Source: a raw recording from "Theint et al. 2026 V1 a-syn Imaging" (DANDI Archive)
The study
Thy1-jRGECO1a mice were injected in primary visual cortex (V1) with alpha-synuclein pre-formed fibrils, which seed aggregates, or a control solution, then imaged awake through a cranial window over the following months. The authors ask how cortical alpha-synuclein pathology affects spontaneous and visually evoked activity.

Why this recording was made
It is one of many sessions, not chosen for what it shows, and may be uneventful. The awake, head-fixed mouse views gratings 5 months after injection; the file does not say which injection it got. Two-photon imaging of upper-layer V1. jRGECO1a brightens when neurons and their processes fire; this channel does not report aggregates. Left: fluorescence, fixed contrast. Right: same field, dF/F over each pixel's 30th percentile in the clip (black 0%, white +60%), smoothed, dim pixels damped; faint flickering grain is photon noise. By protocol, gratings in one of 8 directions appear for 1 s with 3 s gray between; onsets and directions are not in the file. 150 frames, 0 to 59.6 s, each averaging 4 raw frames (10 Hz), so brief events are blurred. Rigidly aligned; depth motion and bleaching uncorrected. Pixels 1.1 µm; the view may be rotated or mirrored. No structures are labelled.

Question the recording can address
What activity, if any, is visible in this field during grating presentation, and where and when?

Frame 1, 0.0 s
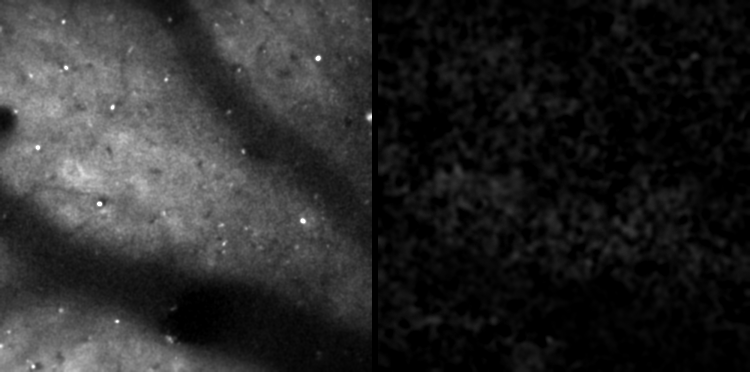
Upper-layer V1 is at or near its resting level of activity as the clip opens. Neurons expressing jRGECO1a under Thy1 fill the tissue with a fine mesh of dendrites and axons. This neuropil makes the diffuse glow between two broad dark bands, probably large surface vessels or their shadows, since blood carries no indicator and absorbs light. Few cell bodies stand out, so the plane probably lies in or near layer 1, where apical dendrites of deeper pyramidal cells meet incoming axons. The small dark spots may be capillaries or unlabelled cells. The sharp bright puncta are probably indicator accumulated in lysosomes, or lipofuscin; they cannot be read as alpha-synuclein aggregates.

When neurons fire, calcium enters through voltage-gated channels, binds jRGECO1a and brightens it. In V1 generally, a grating drives direction-tuned cells through thalamic input and local circuits, while arousal and running shift the whole network. The study asks whether seeded alpha-synuclein changes these responses, but this mouse's injection is unknown.

For now dF/F shows only dim, patchy signal, slightly stronger in the central neuropil and not resolved into any cell or process. That could be weak shared activity or photon noise, and one frame cannot tie it to a grating.

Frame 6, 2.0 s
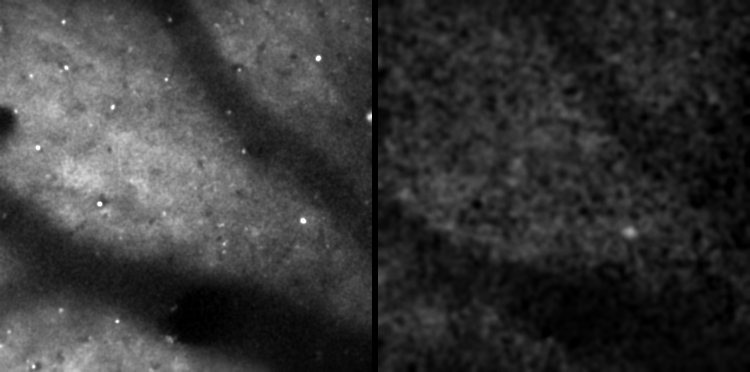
Activity in the neuropil rises weakly and together over these two seconds, slowly at first and then to about 10% above baseline at 2.0 s. dF/F spreads across the tissue between the two vessels and, more faintly, into the tissue beyond them. A rise this diffuse fits many dendrites and axons taking up a little calcium at once, as a grating or a shift in arousal could cause. The sharp bright puncta do not brighten with it, so a change in laser power or a large depth shift is less likely.

Two local signals stand out from this background. A small patch in the central neuropil brightens from 0.4 s, peaks at 1.2 s near 29% while its surroundings are near 5%, and is still raised at 2.0 s, consistent with a calcium transient of its own in a dendrite or a small cell. At 2.0 s a compact spot lights up near the lower vessel to about 43%, where a fainter one appeared at 0.4 s, so the same structure may be firing again. Neither can be assigned to a grating.

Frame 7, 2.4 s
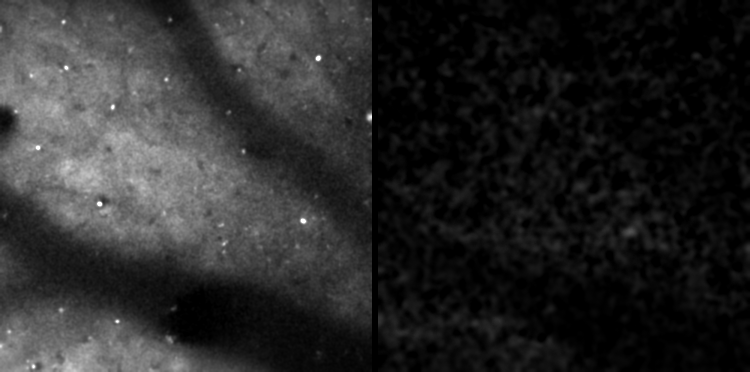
The neuropil falls from about 10% to about 2% above baseline within one 0.4 s step. dF/F drops almost everywhere, on both sides of the vessels, leaving a dim grain little above photon noise. If the rise was neural, the shared input to these dendrites and axons has ended, and pumps and exchangers are clearing calcium so that jRGECO1a releases it. In cell bodies of Thy1-jRGECO1a mice the V1 signal halves in about 110 to 180 ms after a grating response [PMC6181368], so losing most of a weak signal in 0.4 s is within the indicator's reach. Depth motion is therefore not needed to explain the drop. A simple change in overall brightness also fits poorly, because one bright punctum stayed dark in dF/F while the neuropil around it rose.

The compact spot near the lower vessel fades by about half but remains clearly above its surroundings. A decaying local transient in a small cell or process would do this. No new structure becomes active.

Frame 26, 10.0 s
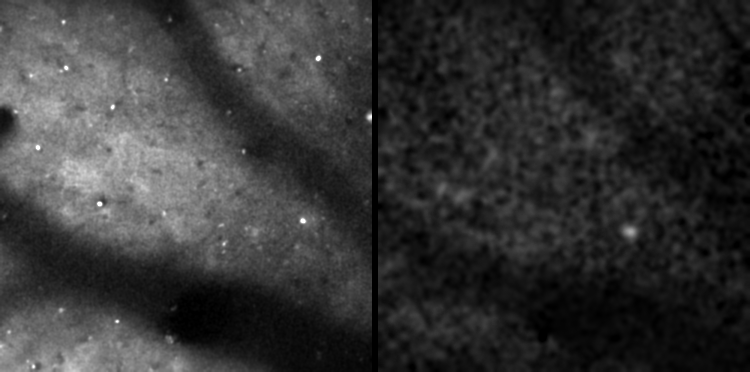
The neuropil swings between weak activity and a clear lull, then recovers to about 9% above baseline at 10.0 s. dF/F is modestly raised at 3.2 to 3.6 s and again at 4.4 s, sinks from 5 s, stays below baseline from 7.6 to 8.4 s, then climbs in steps on both sides of the vessels. Shared input or an arousal shift could raise calcium in many dendrites and axons at once. Below baseline here means only below the level exceeded in 70% of frames, so the lull can simply be quieter neuropil; the bright puncta do not dim during it, which argues against a displaced plane.

The compact structure near the lower vessel fires repeatedly: at 3.6 and 4.4 s (about 35%), more weakly at 5.6 to 6.0 s when the neuropil is already low, and most strongly at 10.0 s (about 44%) after a rise over a second. Its return to the same site makes noise unlikely. It matches no sharp bright punctum, so it is probably a small cell body or a dendrite crossing the plane. The small patch in the central neuropil also brightens again, at 4.8 and 9.6 s. No grating can be assigned.

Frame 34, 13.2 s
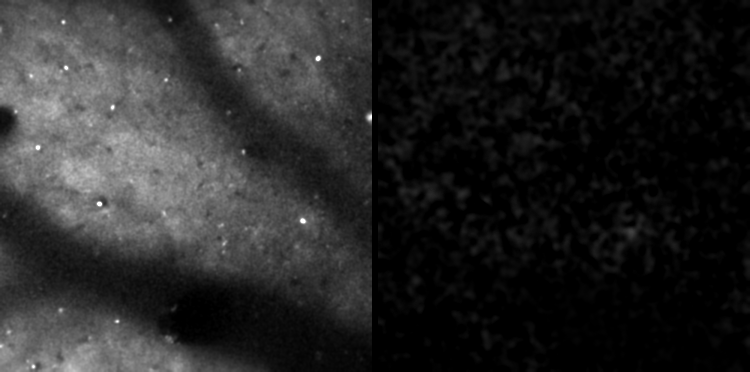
The neuropil falls partway from its 10.0 s peak, rises again to about 8% at 12.4 s, then drops almost to baseline by 13.2 s. The compact structure near the lower vessel fades stepwise, from 44% at 10.0 s to 27, 21 and 13% by 11.2 s. That course, slower than a single-spike decay, fits calcium being cleared and jRGECO1a releasing it after a burst of firing. The structure then fires again, reaching about 35% at 12.4 s together with the neuropil, and keeps about 20% at 12.8 and 13.2 s while the neuropil around it falls nearly to rest. That lag favours activity of its own.

At 11.2 s the neuropil beside and beyond the lower vessel stays raised by about 5% while tissue farther up is near rest, with a boundary running across the field. Local input could do this. Motion during the scan is a weaker explanation, since each frame averages four scans and the bright puncta keep their brightness. The fast drop to 13.2 s is within the indicator's decay rate. Nothing here isolates a grating response.

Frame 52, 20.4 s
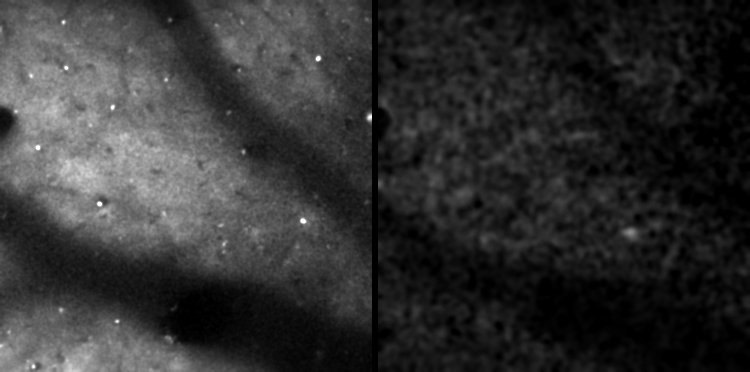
Neuropil activity keeps swinging between weak, shared rises and quiet, while the compact structure near the lower vessel fires at least twice more. The neuropil is raised at 14.4 s, about 6% below baseline at 15.6 and 16.0 s, mildly raised at 18.0 s, below baseline again at 19.6 s and broadly raised at 20.4 s. At 15.6 s even the usual noise grain is missing from dF/F, because values below baseline are shown as black. The bright puncta keep their brightness then, so a real lull in dendrites and axons explains the drop better than depth motion or a brightness change. The lulls at about 8, 15.6 to 16 and 19.6 s fall near multiples of 4 s apart, which hints at the grating cycle.

The compact structure is active at 13.6 s and at 14.4 to 14.8 s, and begins its strongest rise here at 20.0 to 20.4 s, but is silent at 18.0 s although the neuropil is up. This strengthens the case for calcium transients of its own. The small patch in the central neuropil brightens alone at 17.2 s, to about 21% with its surroundings near 3%. At 20.4 s a short, thin line in the central neuropil may be a dendrite or axon firing, but it appears in only one frame.

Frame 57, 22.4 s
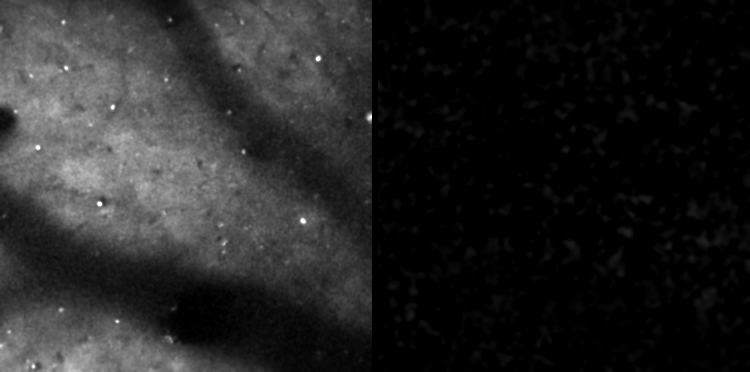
The compact structure near the lower vessel completes its clearest calcium transient so far. It holds a plateau of 36 to 39% from 20.4 to 21.2 s, falls to about 21 to 24% at 21.6 and 22.0 s, and merges with the grain by 22.4 s. A plateau of about a second followed by a fall suits a run of firing, after which pumps and exchangers clear the calcium. Meanwhile the surrounding neuropil takes a different course: it falls by 20.8 s and stays low at 21.2 s, partly recovers by 22.0 s, then drops. That mismatch favours activity of the structure's own over whole-plane motion.

The final neuropil drop, within 0.4 s, takes much of the field slightly below baseline. Dark spots keep the same contrast and the bright puncta change little, so nothing shows a shift in depth; the network may simply have gone quiet. The thin line seen at 20.4 s does not persist, leaving it unconfirmed as a neurite. No grating response can be identified.

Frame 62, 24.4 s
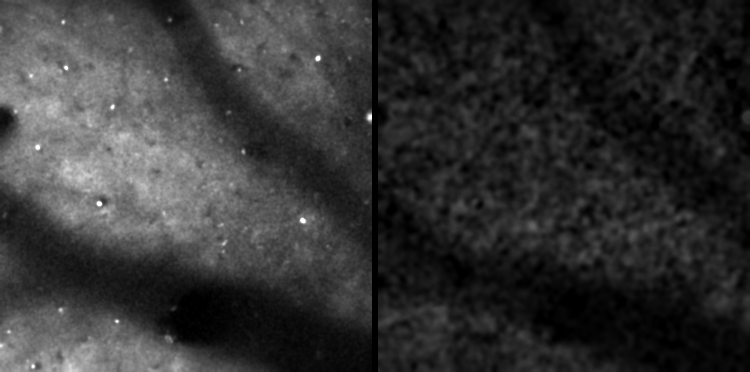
The neuropil stays near or below baseline for about two seconds, lowest at 23.6 s, then brightens across the field to about 8% within one 0.4 s step. A faint rise at 23.2 s, mainly in the tissue on either side of the lower vessel, is too small to count as an event. At 24.4 s dF/F is up in the tissue on both sides of the vessels.

jRGECO1a responds quickly enough for shared input to many dendrites and axons to cause this onset, whether from a grating or an arousal shift. The lull at 23.6 s comes 4 s after the one at 19.6 s, which again fits the grating cycle. A bright punctum in the central neuropil stays dark in dF/F, which argues against a brightness change and, because so small a source would brighten or dim with focus, also against a large return from a displaced plane.

The compact structure near the lower vessel does not clearly exceed the neuropil around it, so this rise happens largely without it. Beyond the upper vessel, faint thin streaks could be neurites, but they appear in only one frame. No grating can be assigned.

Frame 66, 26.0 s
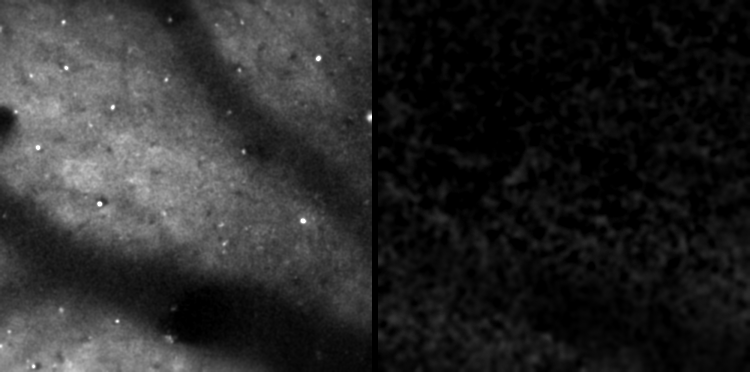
A small structure in the central neuropil produces the clearest local calcium transient here, standing out in raw fluorescence as well as dF/F. It brightens to about 31% at 24.8 s, peaks near 48% at 25.2 s, is back to 21% by 25.6 s and 13% by 26.0 s. It is the same site that brightened at 0.8 to 2.0, 4.8, 9.6 and 17.2 s, so this is a repeatedly active cell or process, not a one-off. A few spikes or a local dendritic calcium event would fit this fast rise and slightly slower fade. Its short, elongated shape suggests a stretch of dendrite or axon.

The neuropil follows a different course. It rises further to about 13% at 24.8 s, then is already falling as the small structure peaks, which favours local firing over whole-plane motion. An oblique band nearby at 25.2 s, already raised at 24.8 s, may be another neurite or part of the same one. By 26.0 s the neuropil is close to baseline, lowest in the tissue toward the upper vessel, a fall the indicator can follow without any motion. The structure near the lower vessel only follows the neuropil, and no grating can be assigned.

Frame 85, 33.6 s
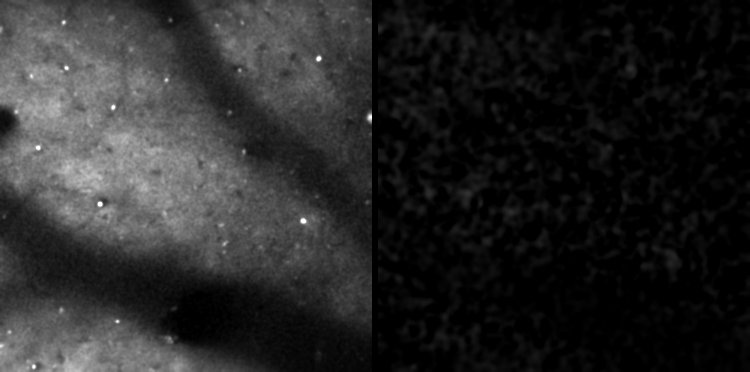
The neuropil passes through two lulls and two modest shared rises, and the compact structure near the lower vessel fires only weakly. dF/F is low at 27.2 s, about 4% below baseline from 27.6 to 28.4 s, up by 4% at 28.8 s, up again at 30.8 to 31.2 s, and back at or just below baseline at 31.6 to 32.0 s. The two lulls are 4 s apart and continue the spacing of those at 15.6, 19.6 and 23.6 s, so a visually driven rhythm is becoming more plausible. Dark spots and bright puncta look the same in the lulls as before, so quieter dendrites and axons are likelier than a displaced plane.

The compact structure brightens to about 17% at 28.8 s and 20% at 30.0 s, roughly half its earlier transients, while its surroundings stay near 3%. The central process stays quiet.

At 32.4 and 32.8 s a weak rise lies mainly in the neuropil near and beyond the lower vessel while tissue farther up is near rest, and by 33.6 s it has faded. Dendrites and axons there may be receiving local input, though the raised zone forms a band across the field, as at 11.2 s. No single grating response can be identified.

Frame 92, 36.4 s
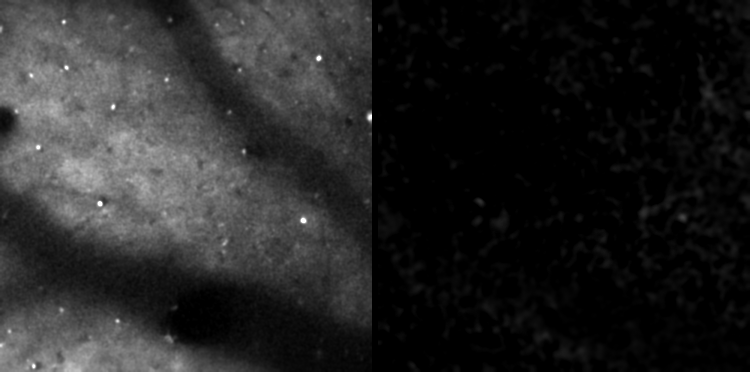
The neuropil makes two weak, shared rises, at 34.0 and 34.8 to 35.2 s, then drops below baseline, most completely at 36.0 s. Neither rise exceeds the earlier swings. Between them, at 34.4 s, signal remains mainly near and beyond the lower vessel, another band across the field. The deep lull at 36.0 s comes about 4 s after the one at 31.6 to 32.0 s, continuing the spacing seen earlier.

By 36.4 s the neuropil recovers unevenly: dF/F returns beyond the upper vessel and where the two vessels converge, while the broad end of the tissue between them stays dark. Dendrites and axons in that part could be receiving local input, and a faint branching streak beyond the upper vessel has a neurite's shape. The tissue also moves: two bright puncta, which should not fire, show small bright rims, and the whole field shifts sideways by well under a micrometre between 36.0 and 36.4 s. A shift that small explains the rims but not a field-wide lull, so the animal may have begun to move as the neuropil recovered.

Neither previously active small structure shows a clear transient, and no grating response can be identified.

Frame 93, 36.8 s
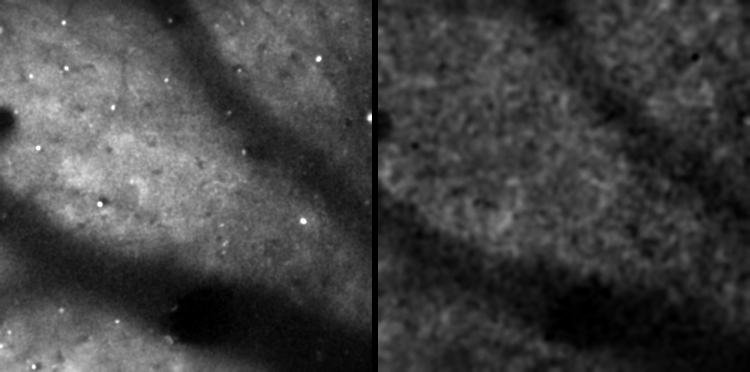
The neuropil brightens across the whole field within one 0.4 s step, from just below baseline to about 16% above it, the strongest rise so far. It includes the broad tissue between the vessels that was dark at 36.4 s. Shared input from a grating or an arousal shift could raise calcium in this many dendrites and axons. The bright puncta do not brighten with the neuropil, as they should if the plane had returned to focus, so a calcium rise is likelier. The field does shift sideways by a fraction of a micrometre, which suggests that the mouse moved, and movement usually comes with arousal.

A small patch in the central neuropil, just above the lower vessel, now brightens with a short curved extension also visible in raw fluorescence. The upper end of the curve is the short process that fired at 24.8 to 25.2 s, and the patch lies where the oblique band appeared then. The two may therefore belong to one curved dendrite, or to the rim of a cell body, brightening again as a unit. Its fade will help separate firing from a change of focus. No grating can be assigned.

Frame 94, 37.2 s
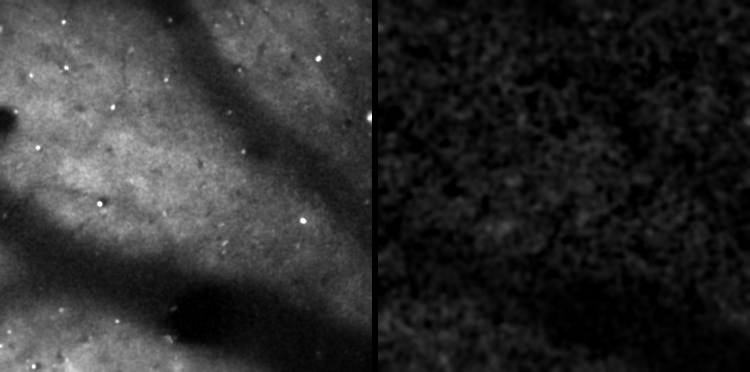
The neuropil loses about two thirds of its rise within one 0.4 s step, falling from 16% to about 5% above baseline on both sides of the vessels. In Thy1-jRGECO1a mice the signal of V1 cells halves in about 110 to 180 ms [PMC6181368], so calcium clearance by pumps and exchangers can account for this fall once the shared input stops. Dark spots and bright puncta look much as before, so a change of depth is not needed.

The short process at the upper end of the curve dims from 30% to about 15% but stays above its surroundings, and the patch just above the lower vessel is also left slightly raised. The curved extension between them has vanished from dF/F and dimmed in raw fluorescence. A local calcium transient would leave such residues, and the process has fired at this site before, so firing is the likelier reading, though a focus change at the extension remains possible. No grating response can be identified.

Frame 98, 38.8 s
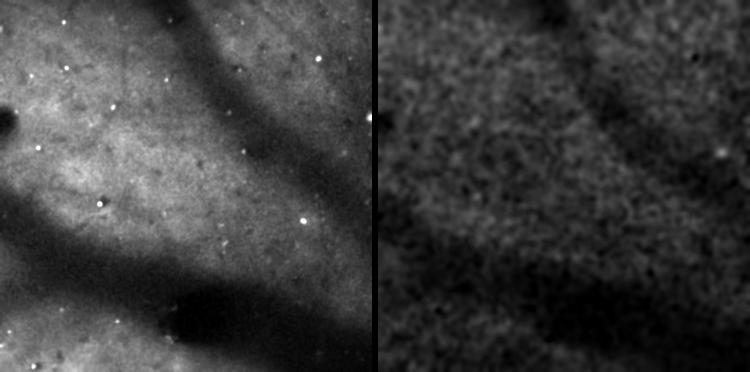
The neuropil touches baseline at 37.6 s, recovers slightly at 38.0 s, then brightens across the field between 38.4 and 38.8 s to about 12%. The broad rise could reflect shared input from a grating or arousal shift loading calcium into many dendrites and axons. The bright puncta do not brighten with it, which does not favour return from a displaced plane. A faint bright rim at a sharp punctum in the central neuropil at 37.6, 38.4 and 38.8 s suggests slight sideways movement, since that punctum should not fire.

A compact spot stands out at 38.8 s on the far side of the upper vessel, faintly in raw fluorescence as well. It reaches about 50% while the tissue around it is near 13%, and the same site had brightened more weakly at 31.2 and 36.8 s. A small cell or neurite is therefore probably starting a calcium transient of its own.

The residue above the lower vessel is barely detectable at 37.6 s and then lost. No grating can be assigned.

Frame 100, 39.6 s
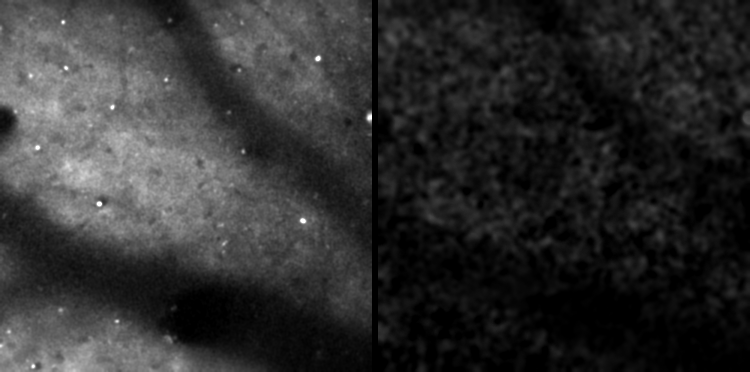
The neuropil holds its shared rise at about 13% through 39.2 s, then falls to about 5% by 39.6 s, still above rest. At 39.2 s the signal is patchier, strongest in the central tissue bordering the upper vessel and just beyond that vessel. Dendrites and axons there may be receiving extra local input. A bright-dark pair at a central punctum at 39.2 s, and a bright edge on another punctum at 39.6 s, suggest slight sideways movement, so individual patches should be read with care. The fall itself is no faster than calcium clearance reported by jRGECO1a allows.

The compact spot beyond the upper vessel is at its brightest at 39.2 s, about 54%, and drops to about 18% by 39.6 s. Two successive bright frames at one place make noise unlikely. Its amplitude, three times that of the surrounding neuropil, suits a calcium transient in a small cell or neurite that joins the shared rise, although a focus change cannot be excluded. No grating can be assigned.

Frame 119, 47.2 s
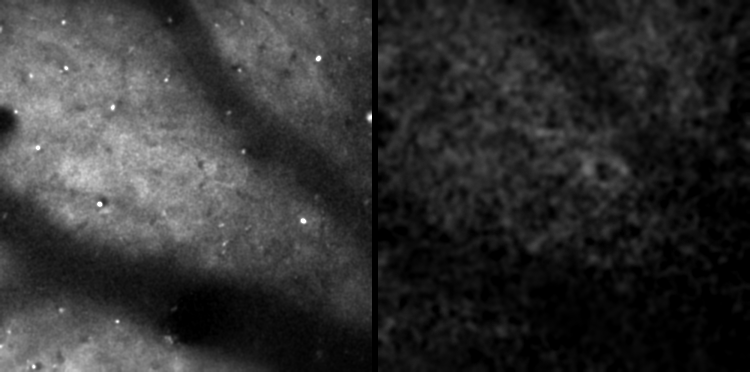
One small structure in the neuropil probably fires at 40.4 to 41.2 s, and the neuropil then rises twice. The structure is a compact spot with a short tail, in the broad tissue between the vessels. It climbs to 19%, 26% and back to 16% in three successive frames while its surroundings stay near 1 to 4%, which suits a local calcium transient in a small cell or neurite. It is gone by 42.0 s. A bright rim beside the round dark hole lasts from 42.0 to 42.8 s, and may be a neurite or a moving vessel edge.

The neuropil peaks at 42.8 s, sinks below baseline from 43.6 to 44.4 s and rises more strongly at 47.2 s, mainly between the vessels. The spot beyond the upper vessel brightens weakly at 42.8 s. Lulls near 28, 32, 36 and 44 s, and rises near 31.2, 39.2, 42.8 and 47.2 s, keep close to the 4 s grating cycle. Irregular swings, as at 36.8 and 42.0 s, run alongside, probably from arousal or movement.

At 47.2 s a ring with a dark centre appears near the upper vessel, brightest on one side. It could be a cell body whose nucleus excludes jRGECO1a, or neuropil around a capillary. Its rim was faintly raised at 41.6 and 44.4 s, hinting at local activity.

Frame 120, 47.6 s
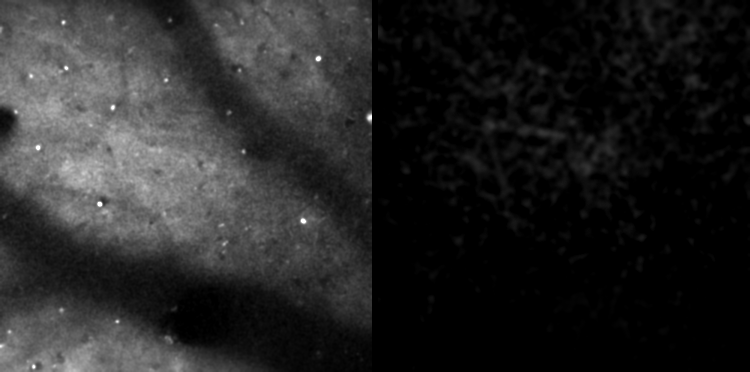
The neuropil falls from its 47.2 s rise to about baseline within one 0.4 s step, most completely beyond the lower vessel, where it drops below, leaving weak, patchy signal higher up. Bright puncta and dark spots keep their brightness and contrast, so the fall is probably calcium clearance after a shared rise, which jRGECO1a can report within 0.4 s, and not a shift in depth. The fall comes about 4 s after the one at 43.6 s.

A thin, straight process in the central neuropil outlasts this fall. A short segment of it reached about 24% at 47.2 s, twice its surroundings. It is now somewhat dimmer but stands out against darker tissue, with fainter signal continuing along its line and a second faint streak running obliquely from near its far end. A dendrite or axon still clearing calcium after firing would look like this. The apparent branch has only one frame behind it.

The ring near the upper vessel loses its outline and leaves a dim patch, so its identity as a cell body remains unconfirmed. No single grating can be assigned.

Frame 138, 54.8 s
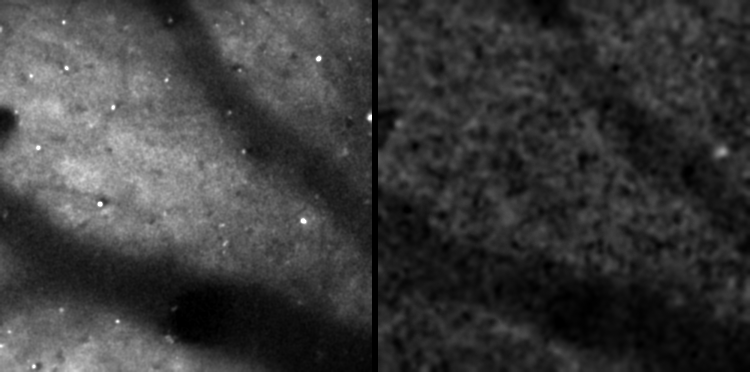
The neuropil falls quiet, then rises twice, ending in one of its strongest and most even rises. dF/F is lowest at 48.4 s, raised at 51.2 s mainly between the vessels, below baseline at 51.6 s, low until 54.0 s and up by 11% across the field at 54.8 s. With the 42.8 and 47.2 s rises, this spacing keeps to about 4 s, as visually driven input would. The vessel bands lift slightly too, because they carry scattered and out-of-focus light from the neuropil; the bright puncta do not lift, which speaks against a brightness change.

Several small structures fire. A patch in the broad tissue between the vessels is raised at 49.2 and 49.6 s, and a spot near it at 53.2 and 53.6 s while its surroundings are dark. The thin process, lost at 48.4 s, brightens again at 49.2 and 50.8 s, which supports repeated activity. The spot beyond the upper vessel returns at 54.4 s and reaches about 59% at 54.8 s, against 15% around it. It is at the same place as at 38.8 to 39.2 s, so it is probably a repeatedly active small cell or neurite.

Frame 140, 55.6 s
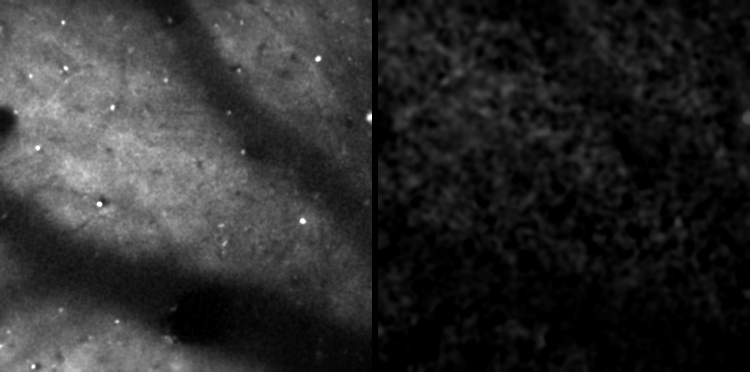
The neuropil loses its strong shared rise over about 0.8 s, from 11% to 8% at 55.2 s and about 5% at 55.6 s. This graded fall suits input that tails off while pumps and exchangers clear calcium and jRGECO1a releases it. Tissue beyond the lower vessel is back at rest by 55.6 s, while signal lingers in the broad tissue between the vessels and toward the upper vessel, so input may last longer there.

The compact spot beyond the upper vessel fades from 59% to 48% at 55.2 s and to about 20% at 55.6 s. With its rise at 54.4 s this makes a transient over four frames, which fits a small cell or neurite firing. It rises and fades along with the neuropil but about four times as strongly, so it probably shares the same input.

A thin oblique streak in the broad tissue at 55.6 s, faint in both fluorescence and dF/F, could be a neurite firing or entering focus. No single grating can be assigned.

